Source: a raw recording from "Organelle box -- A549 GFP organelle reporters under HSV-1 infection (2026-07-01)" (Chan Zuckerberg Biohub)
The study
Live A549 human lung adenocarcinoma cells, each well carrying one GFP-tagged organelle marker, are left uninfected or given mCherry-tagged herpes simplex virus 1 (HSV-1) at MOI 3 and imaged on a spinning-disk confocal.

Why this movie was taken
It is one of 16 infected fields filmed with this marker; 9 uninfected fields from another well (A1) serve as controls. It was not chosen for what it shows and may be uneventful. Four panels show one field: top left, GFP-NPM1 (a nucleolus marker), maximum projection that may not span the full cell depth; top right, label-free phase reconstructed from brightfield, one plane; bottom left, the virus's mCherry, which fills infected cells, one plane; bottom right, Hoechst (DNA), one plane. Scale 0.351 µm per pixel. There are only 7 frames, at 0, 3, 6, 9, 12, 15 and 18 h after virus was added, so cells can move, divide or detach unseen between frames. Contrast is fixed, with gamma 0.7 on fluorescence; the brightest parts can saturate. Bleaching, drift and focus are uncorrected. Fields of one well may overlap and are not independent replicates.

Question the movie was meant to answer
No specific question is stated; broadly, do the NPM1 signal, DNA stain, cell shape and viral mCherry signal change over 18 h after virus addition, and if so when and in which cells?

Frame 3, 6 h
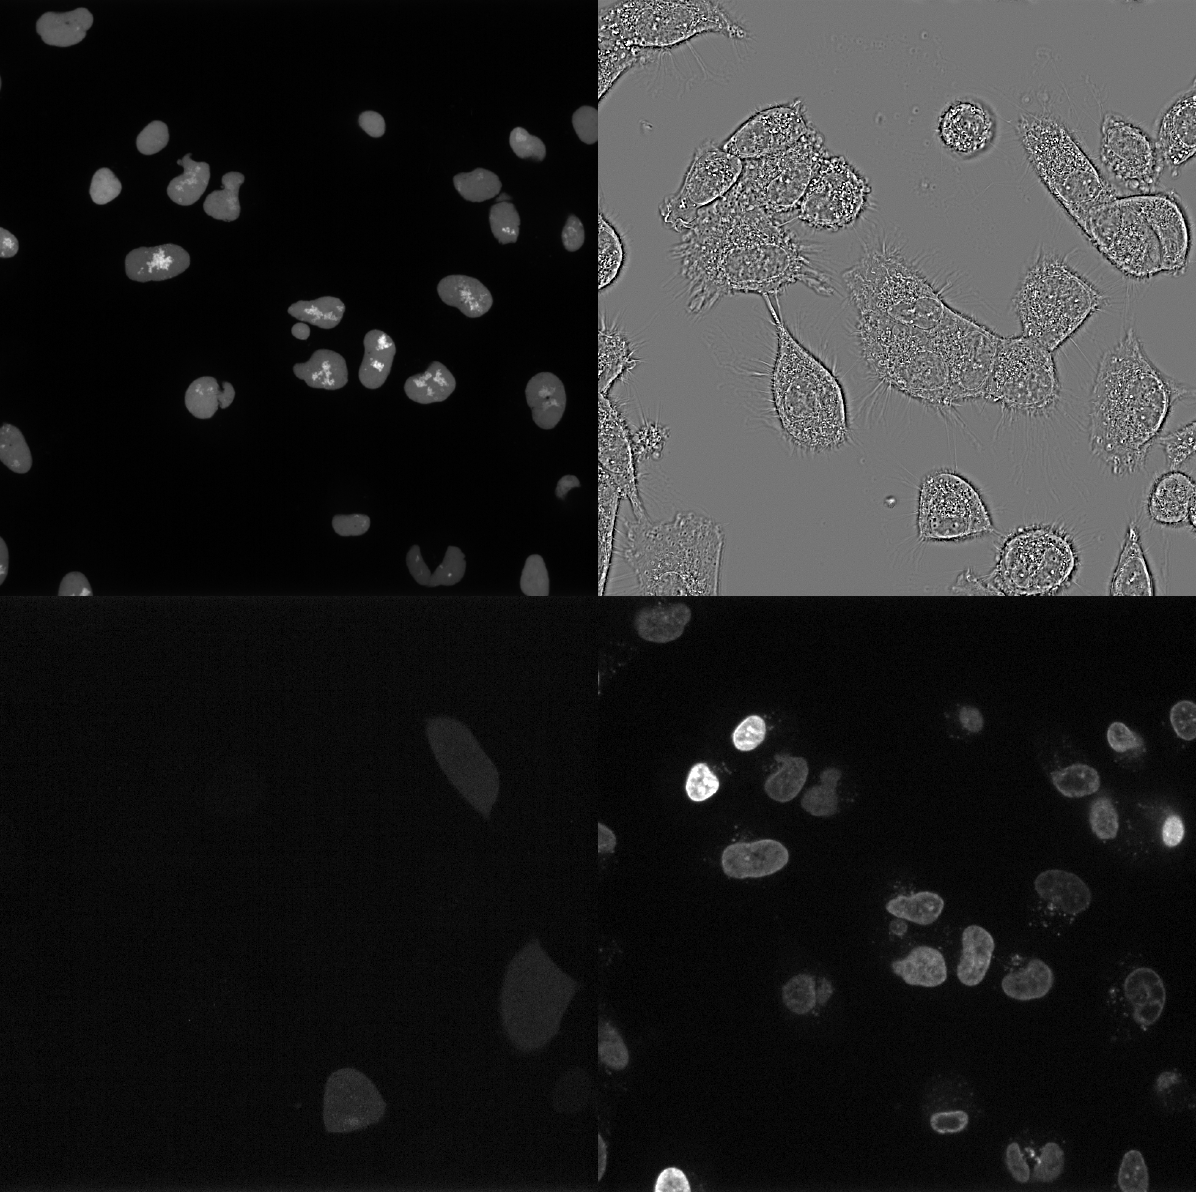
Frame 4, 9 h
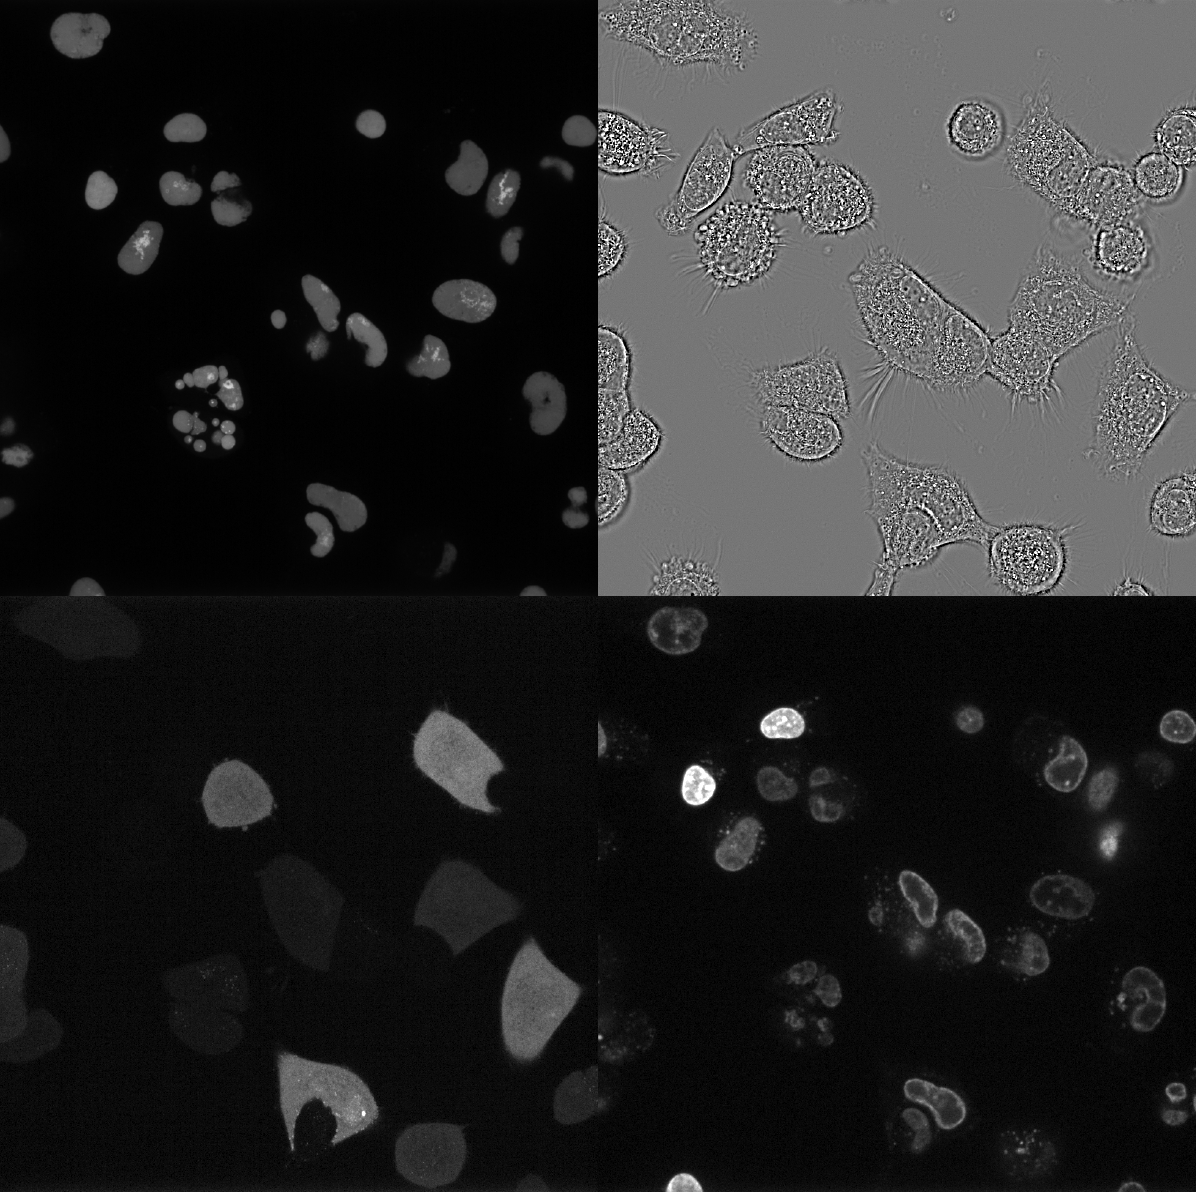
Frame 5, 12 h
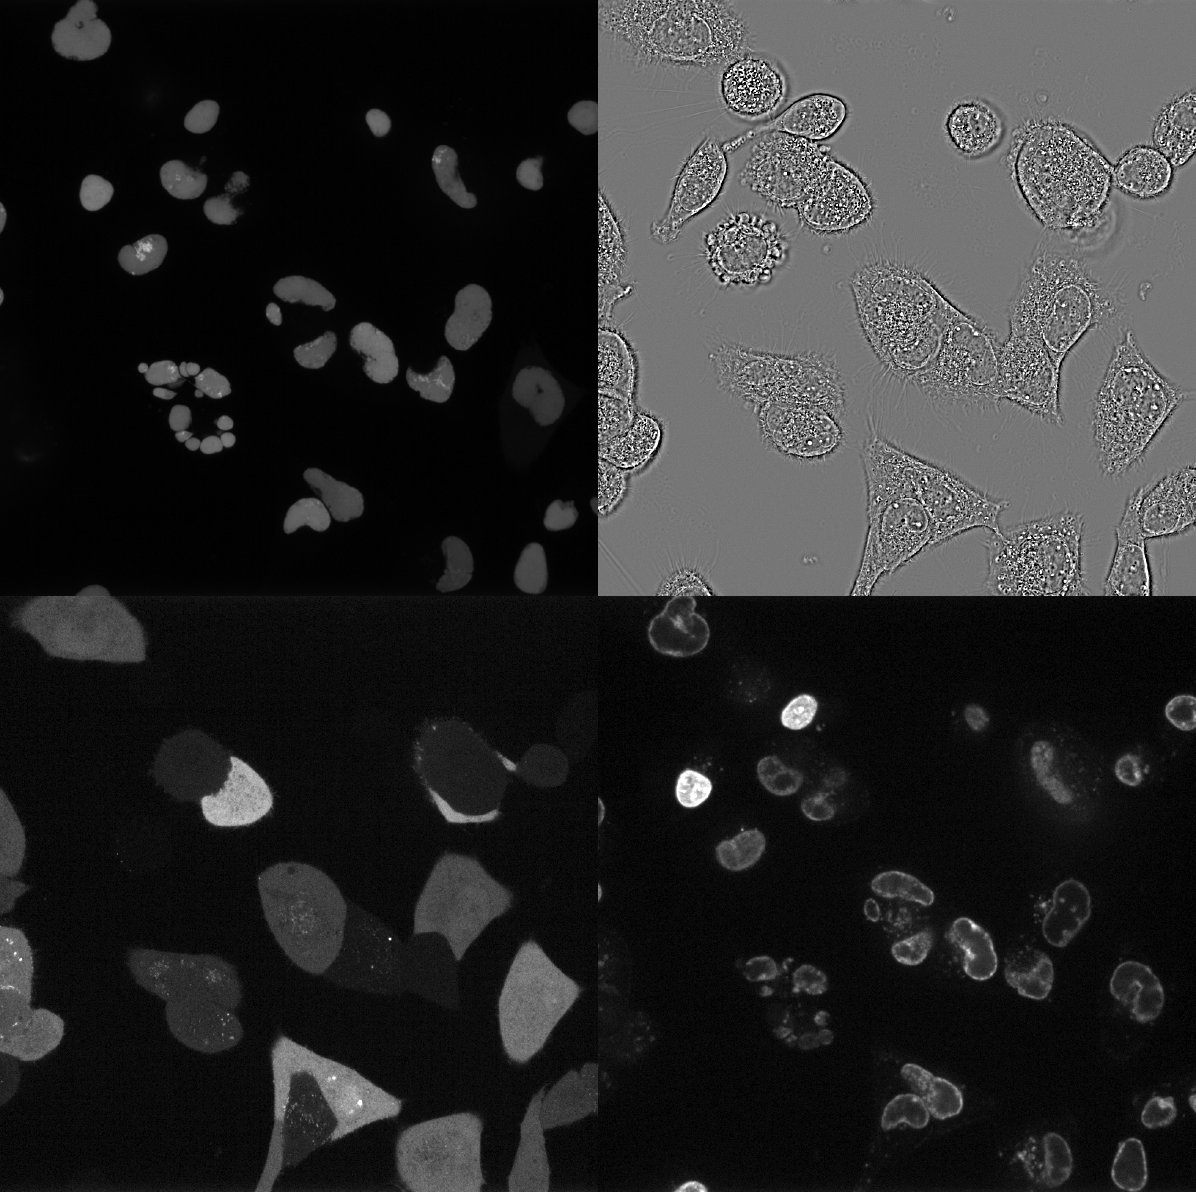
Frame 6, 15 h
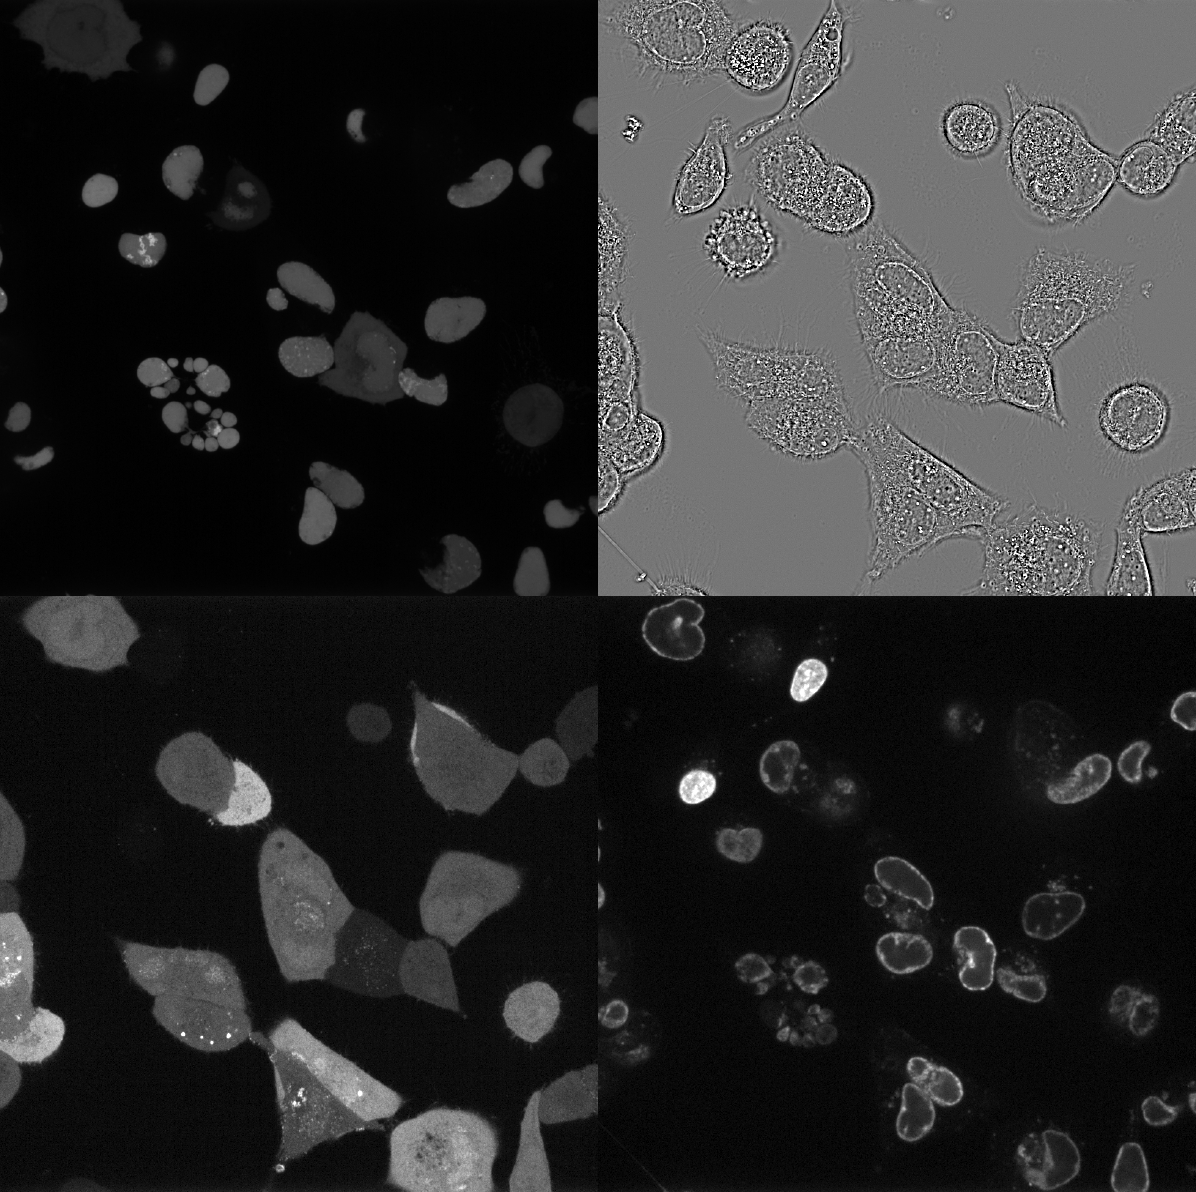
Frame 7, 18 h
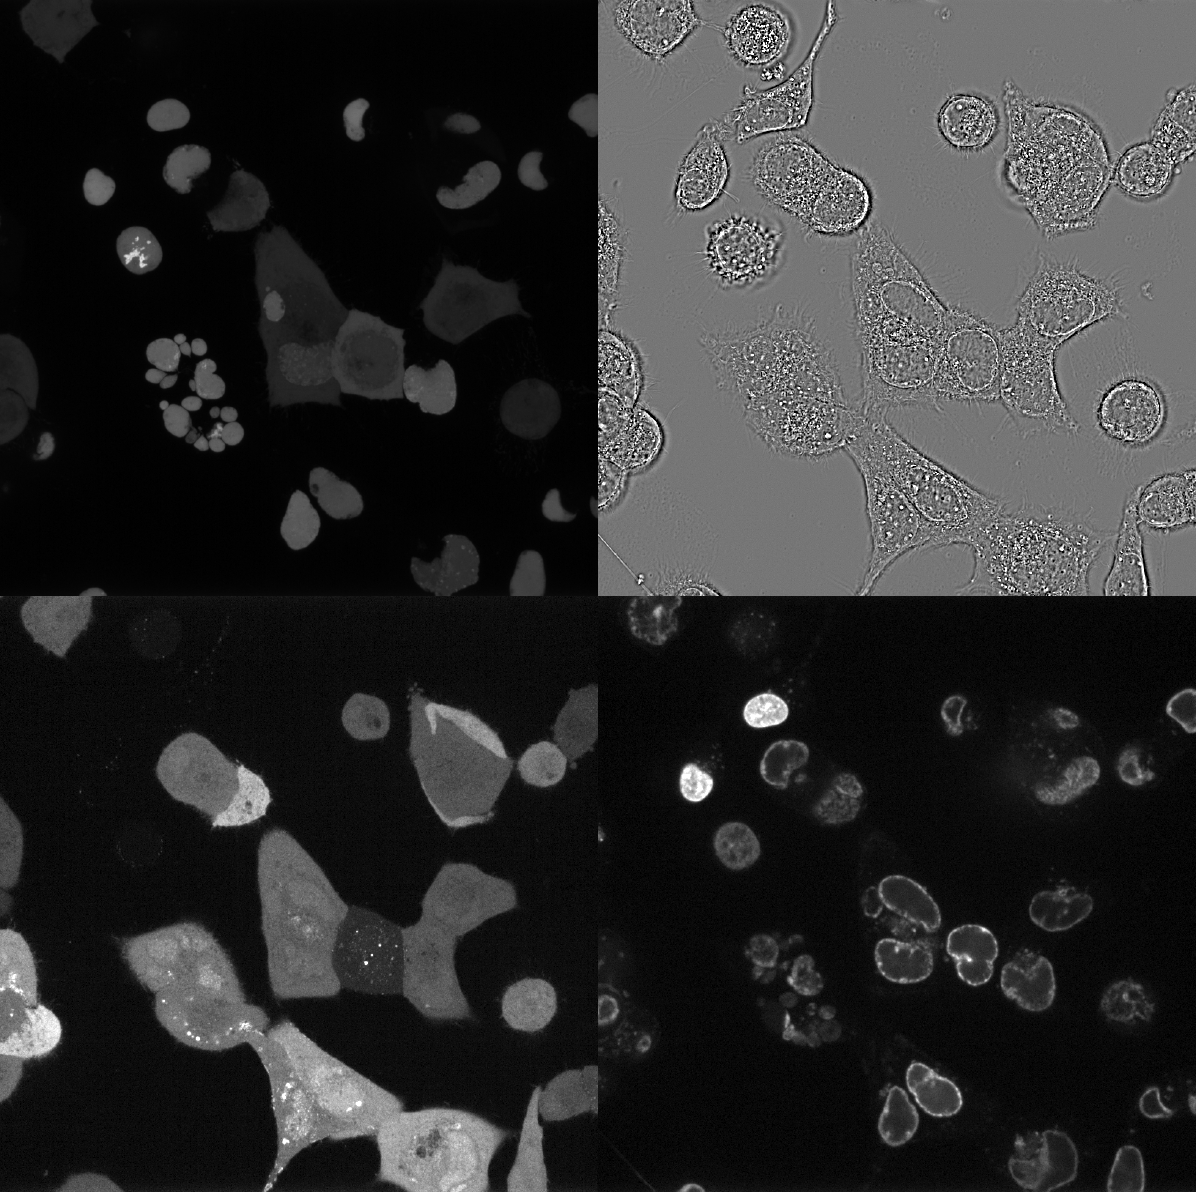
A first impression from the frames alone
NPM1 confinement fails in late-progressing, moderate or weak mCherry cells before it fails in some of the brightest cells. Seen: the central cluster kept nucleoli longest (to 6-9 h) and became mCherry-positive late, yet by 15-18 h several of its cells have GFP-NPM1 throughout the cytoplasm. One of these is among the weaker mCherry expressers. The triangular bright cell at the lower edge, positive much earlier, still has distinct NPM1-filled nuclei. Inference: reporter level and time since reporter onset do not set when the nuclear barrier fails. Cell state, cell spreading and tension on the nucleus, or a viral function not reported by mCherry may matter more. The clustering of leaky cells could also mean a shared local state.

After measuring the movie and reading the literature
NPM1 leaves nuclei regardless of virus-reporter brightness
Eighteen hours into herpes infection a nuclear protein had spread through the whole cell in 21 of 66 infected cells measured, and how brightly a cell showed the virus's red marker did not tell which cells these were.

Two limits come first. No inert nuclear reporter or envelope marker was filmed, so failure of the nuclear barrier is untested; and onset-to-leak timing was followed only in the main movie.

Infected A549 cells lose NPM1-filled nucleoli and first hold the GFP evenly in the nucleus. Later some cells show it throughout the cytoplasm. The first reader saw this in late, moderately or weakly red cells of the central cluster but not in the bright triangular cell below.

The pixels confirm it. Three of four cluster cells leaked by 18 h, including the weakest (mCherry 7.5); M9 did not. The triangle, red by 6 h and at 47.6, stayed at GFP background. But early or bright cells M11 and M3 also leaked, so weak cells are not favoured.

Across four infected fields of one well, 21 of 66 red cells had leaked at 18 h and 45 had not. Median mCherry was 27.2 in both groups (p=0.72); tertiles gave 8/22, 6/23 and 7/21. Thus reporter brightness did not separate the groups, although a moderate effect, hand placement and shared-well dependence remain possible limits. For onset, lags ran from about 3-6 to 9 h, while the triangle held for at least 12 h. This suggests variability, but a delay plus coarse sampling could produce much of it.

The change fell within one 3 h gap in 5 of 6 followed leakers; M11 was intermediate at 12 h, and a bright upper-right cell was partly leaked at 18 h. Leaky cells were not detectably clustered (p=0.35). Tension and spreading were not measured.

One tall cell held two nuclei and a micronucleus. Between 15 and 18 h they fell from about 19-21 to 4.3, 9.5 and 17.7. This hints at nucleus-by-nucleus loss, but is one cell and may be a fusion.

Cause is inferred. Passive mixing predicts equal levels; 9 of 15 leaked cells with a nuclear reading had more GFP in cytoplasm than over the nucleus (corrected in 26). Regulated NPM1 relocation is therefore a serious rival.

Controls speak partly against specificity: they contain diffuse-GFP cells, many in division-like pairs, and at 15 h one control had more diffuse area than any infected field. Only at 18 h did all four infected fields exceed both controls.

The maximum projection could hide a thin leak or distort C/N, and is unlikely to create whole-cell GFP; red bleed-through is excluded by bright cells without GFP. Three-hour frames can make gradual change look abrupt.

Known: HSV-1 pore and envelope impairment (PMC6584977), NPM1 redistribution (PMC3019417), and variable reporter onset (PMC5671993). What is left is a modest single-well observation that late NPM1 spread did not follow reporter brightness.

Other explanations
1. Regulated NPM1 relocation (export, blocked import or lost nuclear binding) without envelope damage: about 35%. For: C/N above 1 in 9 of 15, intact Hoechst rims, NPM1 shuttles. Against: unequal nuclei in one cell (n=1).
2. Mitosis or post-mitotic state as the main cause: about 5-8%. For: controls show diffuse cells, many in division-like pairs. Against: 4 of 4 main-movie cells leaked before 18 h stayed leaked at the later frames, with rim-stained nuclei.
3. Time since onset does set leakage, hidden by 3 h sampling: not excluded. Main-movie lags were about 3-6 h (weak cell), 6 h (M1, M3, M11), 9 h (tall, M10); the triangle, M12, M15 and M9 had not leaked after at least 12, 9, 9 and 6 h.
4. Projection or bleed-through artefact as the whole effect: under 5%. Bright red cells had GFP 0.1-0.26, so no bleed; a thin leak outside the projected depth cannot be wholly excluded.
5. Fusion or overlap: M14, beside the triangle, jumps from about 2-6 to 34.7 at 18 h, and M12 also rises steeply (5.8 to 32.7), so fusion may alter mCherry and weaken it as a stage marker. The tall cell was already binucleate when it turned red, but may be an earlier fusion of unequally advanced cells.

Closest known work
Nearest opened: PMC6584977 (passages; HSV-1 pore and envelope impairment, Us3-dependent, EM/STED, Vero). Same: late envelope impairment in infected cells. Differs: no live single-cell NPM1 or reporter comparison. Left as new: only that, in 66 cells of one well, late NPM1 spread did not follow reporter brightness.
PMC3019417 (opened; UL24 redistributes B23/NPM1): same virus and protein; abstract does not mention spread to cytoplasm.
PMC5671993 (passages; mCherry HSV-1 onset varies by more than 3 h between cells): same reporter heterogeneity; no NPM1 leak in passages read.
PMC5676043 (passages; live imaging of 400 tagged proteins to 12 h): passages report nuclear redistribution of SLTM and YTHDC1, not NPM1 escape.
PMC7948757 (passages; four-stage timestamp virus) and PMC10374626 (passages; cell state): no NPM1 escape in passages read.
PMC3393528 (Grimm 2012, herpesvirus-induced nuclear envelope breakdown): not available; known only from its citation in PMC6584977.

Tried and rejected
Reporter level as predictor: no difference (p=0.95 before correcting misplaced points; p=0.72 after; leaked count 20 before, 21 after). Clustering: not detected (p=0.35), though four fields give little power. Automated diffuse-GFP regions: also catch control cells (15 h: controls 5 and 3 regions, infected 6, 5, 6, 0; 18 h: controls 4 and 1, infected 8, 9, 8, 5), so not infection-specific at 15 h. Mass balance: summed maximum projection round the central cells rose from 68k to 119k between 9 and 18 h; a maximum projection does not conserve signal, so not used. Some tracking points in a check fell on nuclei or neighbouring cells (M3 and M10 at 9 h, the weak cell and M12 at 12 h; probably the triangle at 9 h) and were not used for leak timing. Onset was not tracked in the other fields. Search limit reached.

